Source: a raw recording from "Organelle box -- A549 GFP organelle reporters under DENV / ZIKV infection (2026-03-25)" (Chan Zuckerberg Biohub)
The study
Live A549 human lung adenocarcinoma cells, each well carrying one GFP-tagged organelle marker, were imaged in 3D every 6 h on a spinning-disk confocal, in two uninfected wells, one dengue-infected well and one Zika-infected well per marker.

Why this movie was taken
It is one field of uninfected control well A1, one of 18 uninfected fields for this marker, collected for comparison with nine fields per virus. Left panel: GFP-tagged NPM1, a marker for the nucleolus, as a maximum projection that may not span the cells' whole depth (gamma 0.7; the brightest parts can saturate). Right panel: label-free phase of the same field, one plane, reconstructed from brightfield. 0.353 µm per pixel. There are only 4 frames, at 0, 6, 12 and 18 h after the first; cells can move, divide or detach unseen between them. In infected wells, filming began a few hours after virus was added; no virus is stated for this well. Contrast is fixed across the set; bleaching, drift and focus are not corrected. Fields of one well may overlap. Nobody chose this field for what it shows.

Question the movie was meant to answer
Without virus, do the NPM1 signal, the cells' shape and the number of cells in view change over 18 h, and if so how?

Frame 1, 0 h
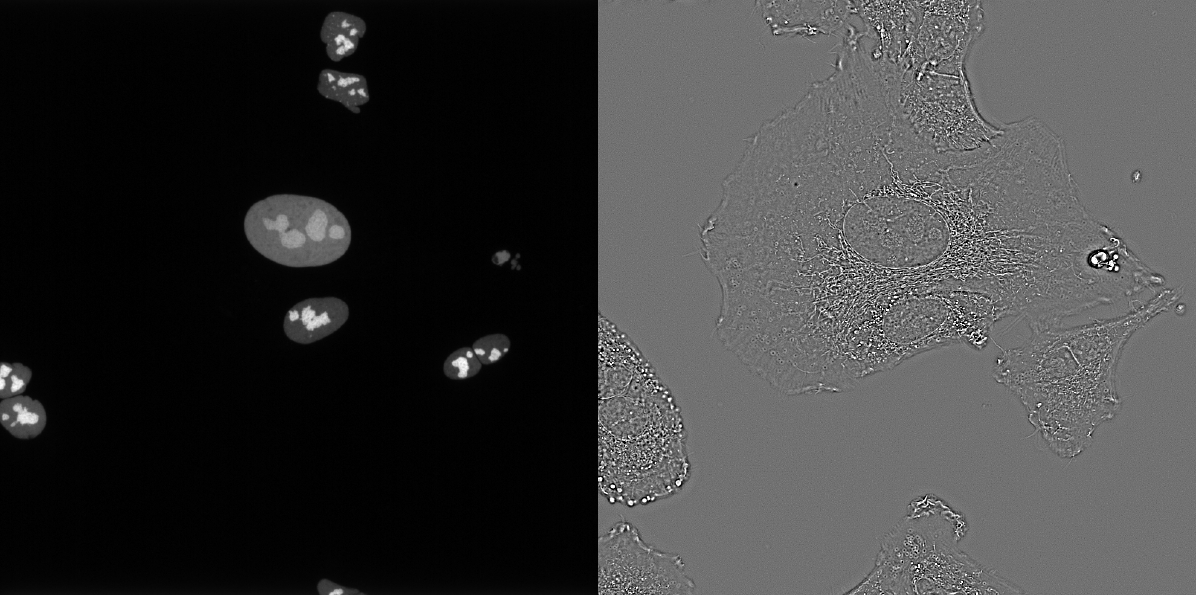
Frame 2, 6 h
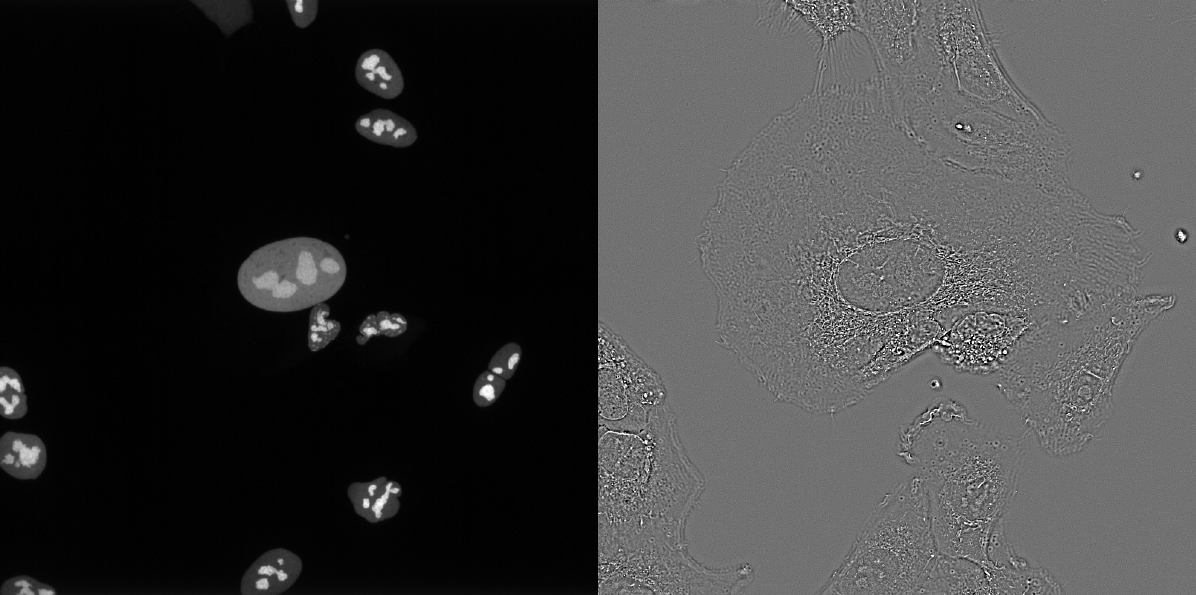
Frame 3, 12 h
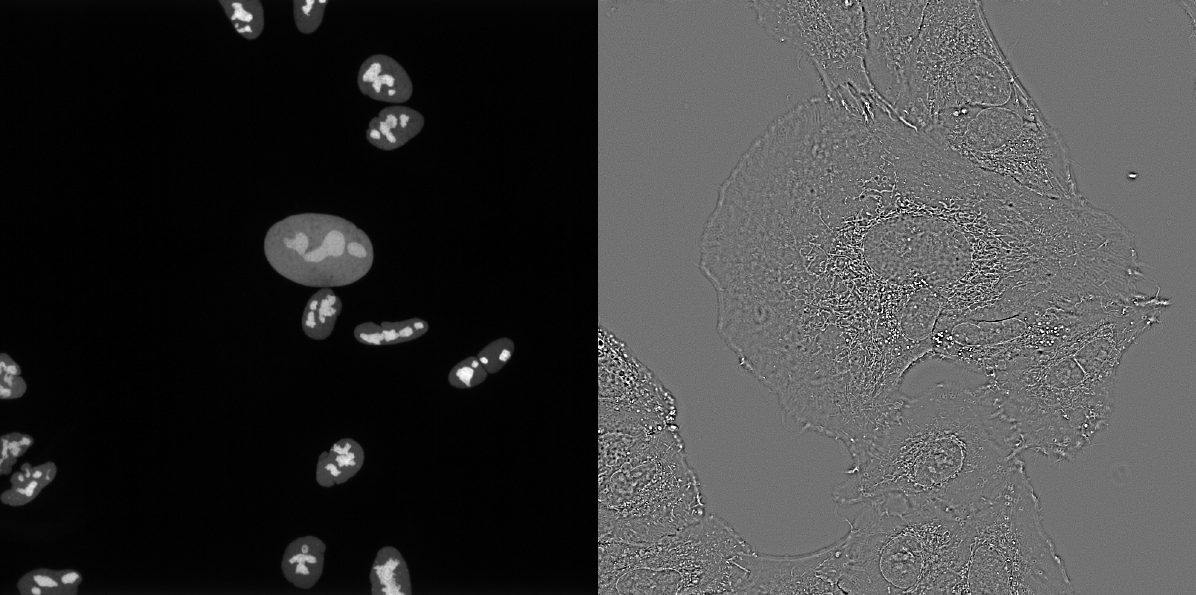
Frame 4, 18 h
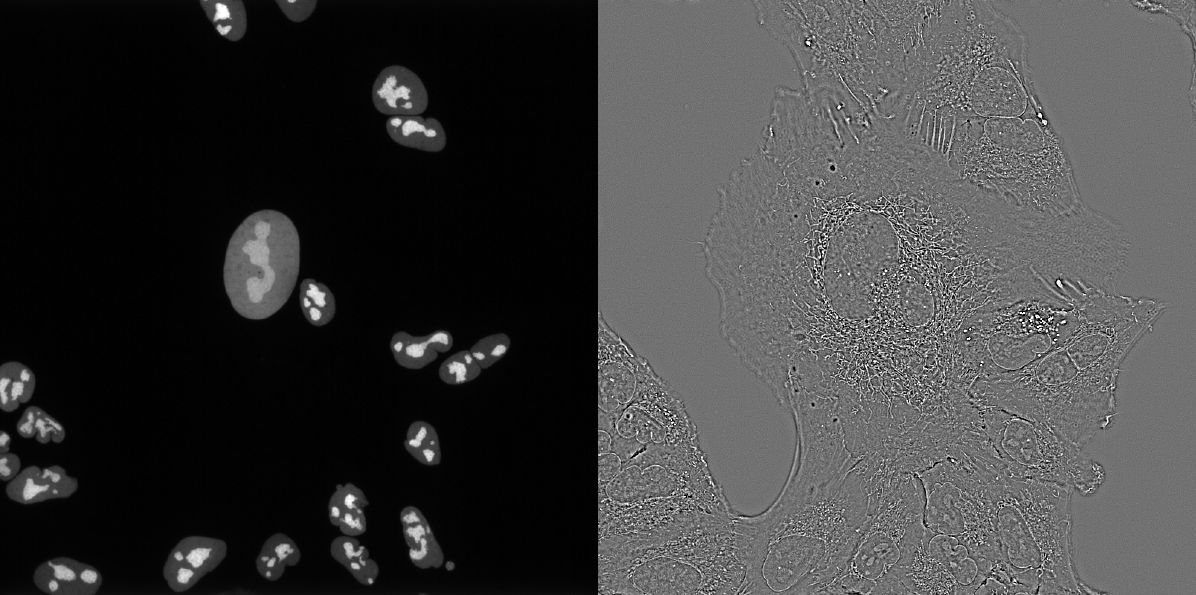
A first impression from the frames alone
Small nucleoli face each other across the contact of the paired nuclei in every frame. Seen: in all four frames each nucleus has a small NPM1 body close to the shared interface, opposite its partner's, while the larger outer nucleoli change shape and the pair turns. Known: nucleoli form on rDNA of acrocentric chromosomes, and rDNA is among the last DNA to separate at anaphase. Inference: the pair may be products of failed cytokinesis held together by an unresolved rDNA-bearing chromatin link that anchors a nucleolus on each side. Mirror-symmetric inheritance of chromosome positions, or a deeply constricted single nucleus, would look similar. The earlier notes record the mirroring but do not explain it.

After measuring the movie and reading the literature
Facing nucleoli in two touching nuclei, perhaps chance
In one uninfected lung cancer cell that seems to hold two touching nuclei, a small nucleolus sits on each side of the contact at all four time points over 18 hours; chance placement could give this, and no sign of a link between the nuclei was found, although DNA itself was not imaged.

What could not be tested comes first: no DNA, lamin or rDNA label and no 3D stack exist here, so a DNA link is neither seen nor excluded, and only four comparison cells could be measured.

The observation is real in one pair of nuclei, in 4 of 4 frames. One spread cell beside the giant cell appears to hold two nuclei pressed into a flat contact. Each has a small NPM1 body within about 1 µm of the contact while the pair turns by up to 26 degrees and back. The bodies lie 1.3-1.6 µm apart and are shifted 0.8-1.2 µm along the contact, so they face without being exact mirror images.

Scattering the same bodies at random inside the same nuclei brings them this close in 2-3% of trials. The frames are one arrangement, chosen because it looked striking. Among other seam-separated instances in six movies, 1 of 34 passed p<0.05, and it is a lobed nucleus; most are probably neighbouring cells. Of four candidate same-cell pairs, none passed p<0.05, but one in the Zika well came close (p 0.054; p 0.04 in the first list). That counts against a firm verdict of chance, and I lowered its probability to about 55%. Sister symmetry or a mild positional tendency is the main rival.

Is there a link? The dark seam is unbroken in every frame. It brightens opposite the bodies, but no more than the summed halo of the two nucleoli predicts. The prediction overshoots, so a faint bridge could still hide. Nor is an anchor needed for persistence: the outer left nucleolus, away from the contact, drifts 0.34 µm rms against 0.20 and 0.26 for the inner ones. The inner ones are nonetheless the steadiest, and the outer right body drifts 1.3 µm.

The GFP image is a maximum projection, so bodies at different depths could look opposed. It is unlikely to have made the bodies themselves, which recur in all frames.

The nearest paper opened, PMC2658736, finds that human daughter pairs usually differ in nucleolar number and keep chromosome arrangement only partly; it does not treat touching nuclei. rDNA bridges are described in anaphase, not as interphase anchors. The record is silent; no dataset paper could be sought before searches ran out.

Conclusion: one confirmed arrangement; the rDNA-link reading is unsupported; chance with slow interphase motion is the leading account, not a proven one. Facing frequency in many verified binucleate cells, with DNA and lamin in 3D, would decide.

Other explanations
1. Partly symmetric sister nuclei, or another positional tendency in binucleate cells: about 36%. For: one inner and one outer body on each side in frames 2-4, similar areas (113 and 104 µm², frame 1), the borderline Zika-well pair. Against: left nucleus has 1.4-1.6 times the integrated GFP of the right; the third body in frame 1 has no partner; offsets 0.8-1.2 µm (inner) and 2.2-3.2 µm (outer); human daughter pairs usually differ in nucleolar number (PMC2658736). Division was not filmed; two bodies per nucleus cannot test symmetry well.
2. Unresolved rDNA link anchoring a nucleolus on each side: about 4%. For: rDNA ultrafine bridges occur in undamaged anaphase (PMC8565832); inner bodies are the steadiest. Against: the seam is unbroken. Its signal rises opposite the bodies by up to 0.25-0.52 of nucleoplasm, but the summed halo measured around other parts of these nucleoli predicts up to 0.64-0.84, and no position exceeds the prediction. The prediction overshoots, so a weak bridge could hide beneath it; NPM1 does not mark DNA.
3. One deeply constricted nucleus: about 3%. A full-width seam in GFP and phase argues against; a narrow connection out of the phase plane is not excluded.
4. Display or projection artefact: about 2% for the bodies themselves, which recur in four frames while the pair turns. Projection could, however, bring bodies at different depths into apparent opposition.

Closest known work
PMC2658736 (opened, passages and discussion), the nearest: HepG2 daughters; 19-24% of daughter pairs share nucleolar number, as random pairing predicts; NOR-chromosome arrangement only partly conserved. Same: nucleolar layout compared between sister nuclei. Differs: separated daughters, no position relative to a contact. Its Fig. 1 caption says the later-G1 chromatin pattern stays largely unchanged, which fits persistence here.
PMC2475583 (opened, passages): small asymmetry of UBF-loaded NORs between telophase daughters; no contact.
PMC8565832 (opened, passages): rDNA ultrafine bridges in undamaged anaphase; no interphase anchoring.
PMC8015717 (opened, passages): NOR territories inside one nucleolus.
PMC5412395 (opened, passages): binucleate cells by furrow regression; the passages returned did not mention nucleoli.
Berr and Schubert 2007 (transient mirror symmetry, Arabidopsis): reference title only, in PMC2658736, not opened.
What is left as new: only a single described case of nucleoli facing a contact; no paper on this was found.

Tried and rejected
Automatic pair list split single lobed nuclei into false pairs; replaced by requiring a dark seam along at least 90% of the contact. That stricter filter also dropped a borderline Zika-well pair, so it was retested by hand seeding. Seam brightening as a bridge: no more than summed halo predicts. Stability as proof of anchoring: a non-contacting nucleolus is nearly as stable. Mirror-symmetry test not pursued: two bodies per nucleus. In a check, other5 frames 1, 3, 4 and other6 frame 2 were discarded (merged nucleoli, cropped or merged nuclei, or few valid placements); other5 frame 1 read p 0.067 on 178 draws but is unreliable. The null ignores depth and nucleolar preferences.

